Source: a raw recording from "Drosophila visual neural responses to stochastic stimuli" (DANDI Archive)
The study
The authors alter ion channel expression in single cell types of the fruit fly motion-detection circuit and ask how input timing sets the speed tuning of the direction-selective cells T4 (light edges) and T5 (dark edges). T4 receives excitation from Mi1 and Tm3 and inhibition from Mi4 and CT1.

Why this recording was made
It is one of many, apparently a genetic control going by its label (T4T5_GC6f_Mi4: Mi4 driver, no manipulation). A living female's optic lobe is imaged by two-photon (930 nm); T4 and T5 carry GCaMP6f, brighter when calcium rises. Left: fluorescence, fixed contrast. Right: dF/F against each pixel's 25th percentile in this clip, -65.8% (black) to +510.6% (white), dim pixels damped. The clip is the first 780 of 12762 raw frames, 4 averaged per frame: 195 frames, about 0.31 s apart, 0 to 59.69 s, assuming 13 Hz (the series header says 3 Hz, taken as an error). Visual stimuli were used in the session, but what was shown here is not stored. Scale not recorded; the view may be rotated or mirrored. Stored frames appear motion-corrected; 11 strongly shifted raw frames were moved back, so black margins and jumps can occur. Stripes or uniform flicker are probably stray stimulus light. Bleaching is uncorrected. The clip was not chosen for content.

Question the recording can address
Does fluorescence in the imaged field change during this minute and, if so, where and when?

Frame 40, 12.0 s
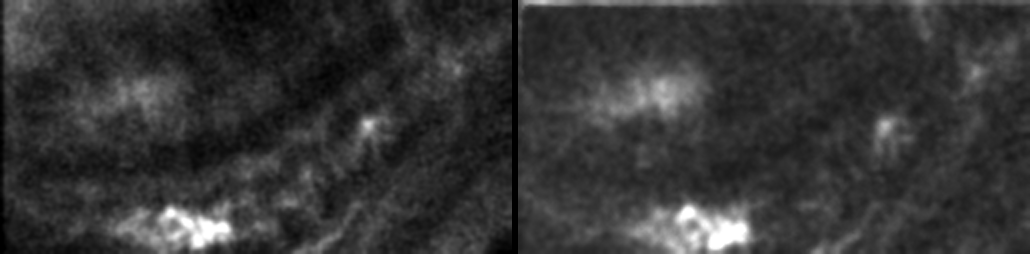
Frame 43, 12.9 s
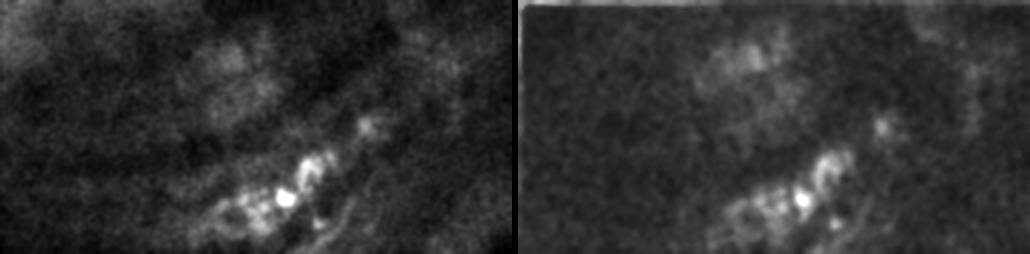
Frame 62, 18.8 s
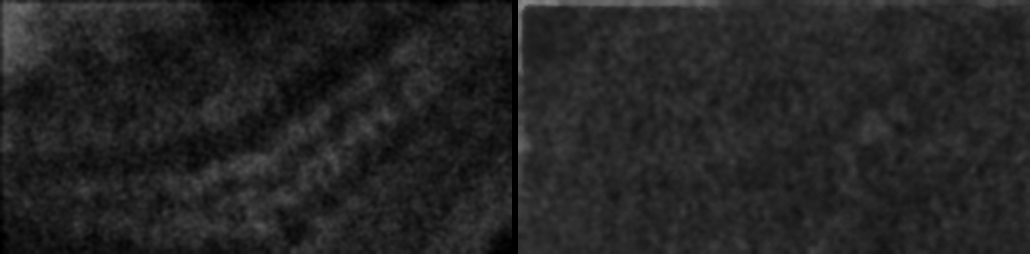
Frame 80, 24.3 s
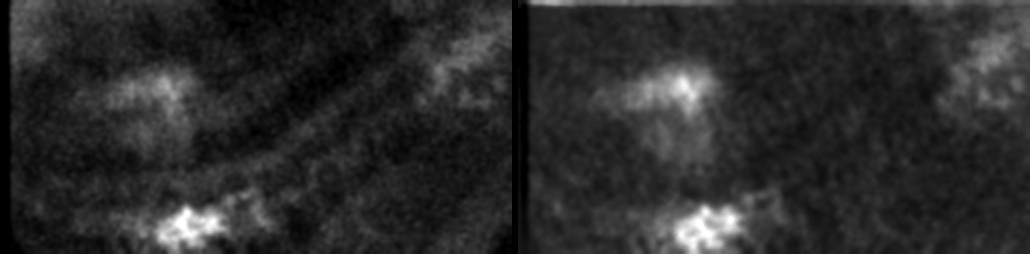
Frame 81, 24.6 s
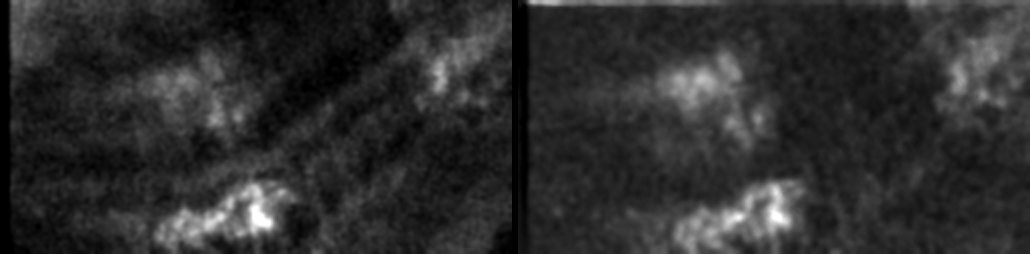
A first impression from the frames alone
Opposite sweeps use nested pairs of zones: the outermost two for one direction, the two flanking the gap for the other. Seen: sweeps at about 11-14 s and 23-26 s run mainly in the outer band plus the far zone across the gap. Sweeps at about 34-37 s and 46-49.5 s run the opposite way, mainly in the inner band plus the gap-flanking zone. Known: four cardinal directions occupy four lobula plate layers with opposite directions side by side [PMC5582866], and diagonal motion activates two cardinal regions [PMC5047565]. Inference: if the zones are layers 1-4 in order, two exactly opposite diagonals would recruit 1+4 and 2+3, or the reverse, which is the nested pattern seen. Purely horizontal or vertical motion would light only one layer of an adjacent pair. The dark gap would then be the border between layers 2 and 3.

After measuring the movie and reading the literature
Opposite motion partly lights nested layer pairs
In a fly's motion-vision centre, waves of activity running one way lit the two outermost of four stacked zones and one of two waves running back lit the two inner ones throughout, but this four-zone pattern was complete in only 3 of 8 half-fields measured in four flies, and its cause was not tested.

The tests that would settle this cannot be run here: there is no stimulus log, layer marker, orthogonal motion or repeated cycle, and the source paper could not be opened. The pattern is also incomplete. In the third wave the gap-flanking zone hardly responds except at the right end, so the proposed inner pair holds along the arc in one of two return waves. Across four measurable flies the four-zone pattern is complete in 3 of 8 half-fields.

What is seen: four waves run along curved bands of T4/T5 tissue, two left to right, two back (rho +0.99, +0.98, -0.98, -0.97 in the dominant band). In this movie 7 of 8 whole-arc direction signs match the first reader's scheme: outer and far zones favour the first direction, the inner band the second, and the near zone the second only in the fourth wave. Those seven survive zone shifts of up to 12 px in the left half; windows without waves give indices of at most 0.17 there.

Two other flies (15983274, 15983157) match 8/8 signs in their left halves, 6/8 and 5/8 on the right; 15982860 matches 5/8 in each half. Two more flies show only the lower pair. By zone, inner and outer match in 15/16 each, near in 13/16, far in 9/16. The opposed inner/outer pair therefore generalises to the four flies measured; the nested second pair does so only in part.

Neighbouring zones with opposite preferences are expected of lobula plate layers, so I think the zones are those layers (75%). Recruiting one member of a second pair suggests some obliqueness between motion and layer axes (60%). The far zone's opposite sign in the right halves of two flies fits a small oblique component better than a fixed diagonal, but 3 of those 4 values are no larger than seen without a wave, and unequal stimulation could explain them. Tilt and non-cardinal tuning cannot be separated. Light/dark order is inferred from background light. Movement of paired zones in register is not evidence for pairing, since other pairs correlate as well.

Could processing have produced it? Stray light is uniform and was subtracted. Averaging four frames blurs the waves over 0.31 s but cannot reverse them. Frames were shifted at the fourth wave's onset, but later frames keep the pattern and residual shift is at most 2 px. The one-minute excerpt limits each condition to one wave, the main weakness.

PMC5047565 already reports that diagonal motion recruits two cardinal regions. This is an illustration of known coding, with an unproven hint of position dependence.

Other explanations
1. Deliberate 45-degree diagonal. For: the nested pairing, 7/8 signs in the main movie. Against: far-zone signs vary along the arc and s3 lacks near. About 15%, inside the oblique family.

2. Zones across the gap are T5 dendrites or other lobula neuropil. For: dimmer, more diffuse; near in the main movie responds mainly in s4, an inferred dark edge, as T5 would. Against: opposite far/near preference in two other flies at both inferred polarities. About 15%.

3. A fold cuts the same two layers twice. For: mirror order. Against: far reverses sign while inner does not (15983274, 15983157 right halves). About 7%.

4. Artefact: stray light, focus, shift, projection or averaging. For: s4 onset coincides with strong shifts (frames 153-155); the dF/F display inflates the dim gap. Against: travelling, direction-reversing waves; floor-subtracted values; residual shift at most 2 px in the main movie (3 px in 15983274); robust to +/-12 px zone moves. Under 3% for the outer/inner pair and the far zone in the main left half; perhaps 10% for weak right-half values.

5. Chance of few trials or unequal stimulation along the arc: one sweep per condition and no log. Can explain the s3 near failure and right-half differences without any tuning change. About 25% for those differences.

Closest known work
Nearest: PMC5047565 (opened). Same: T4/T5 terminals in the lobula plate; diagonal motion activates regions overlapping the two vector-correlated cardinal regions (backward-downward: 34.8% and 48.1%; the other two 3-6%), which already predicts complementary pairs for opposite diagonals. Differs: gratings of known direction; no travelling sweep or nested outer/inner layout in the passages read. What is left as new is only the simultaneous view of waves in nested zones, and a possible change of the far zone along the arc.

PMC8769539 (opened). Same: T4/T5 terminals, ON and OFF edges, tuning graded with position, many cells in layers A and B tuned diagonally. Differs: per-cell tuning; there layers C and D are the more uniform ones, which does not directly predict a far/near pair (if layers 3/4) that varies while inner/outer stays stable.

PMC12488493 (opened). T4 preferred directions leave the cardinal axes away from the eye's centre; electrophysiology and EM.

PMC5582866 (opened). Layers 1-4: front-to-back, back-to-front, up, down; nearly identical preferred directions within a layer.

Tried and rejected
- Whole-arc indices in other flies: far ambiguous (15983274 +0.04/+0.22; 15983157 -0.03/+0.08) or against (15982860 -0.29/0.00). Post hoc halves showed opposite signs cancelling in the first two.
- In-register movement as evidence for pairing: rejected, unclaimed pairs correlate as well.
- Outer is weak or wrong in 15983157: +0.02 (left, s2/s4) and -0.12 (right, s1/s3); its lower edge is cropped.
- Display dF/F without background subtraction inflates the dim gap; not used for indices.
- 15983166 (hand-drawn gap does not give four layers) and 15983382 (weak signal in s2/s4) excluded from the counts.
- Arc-wide near-zone brightening at frames 161-168 not pursued.

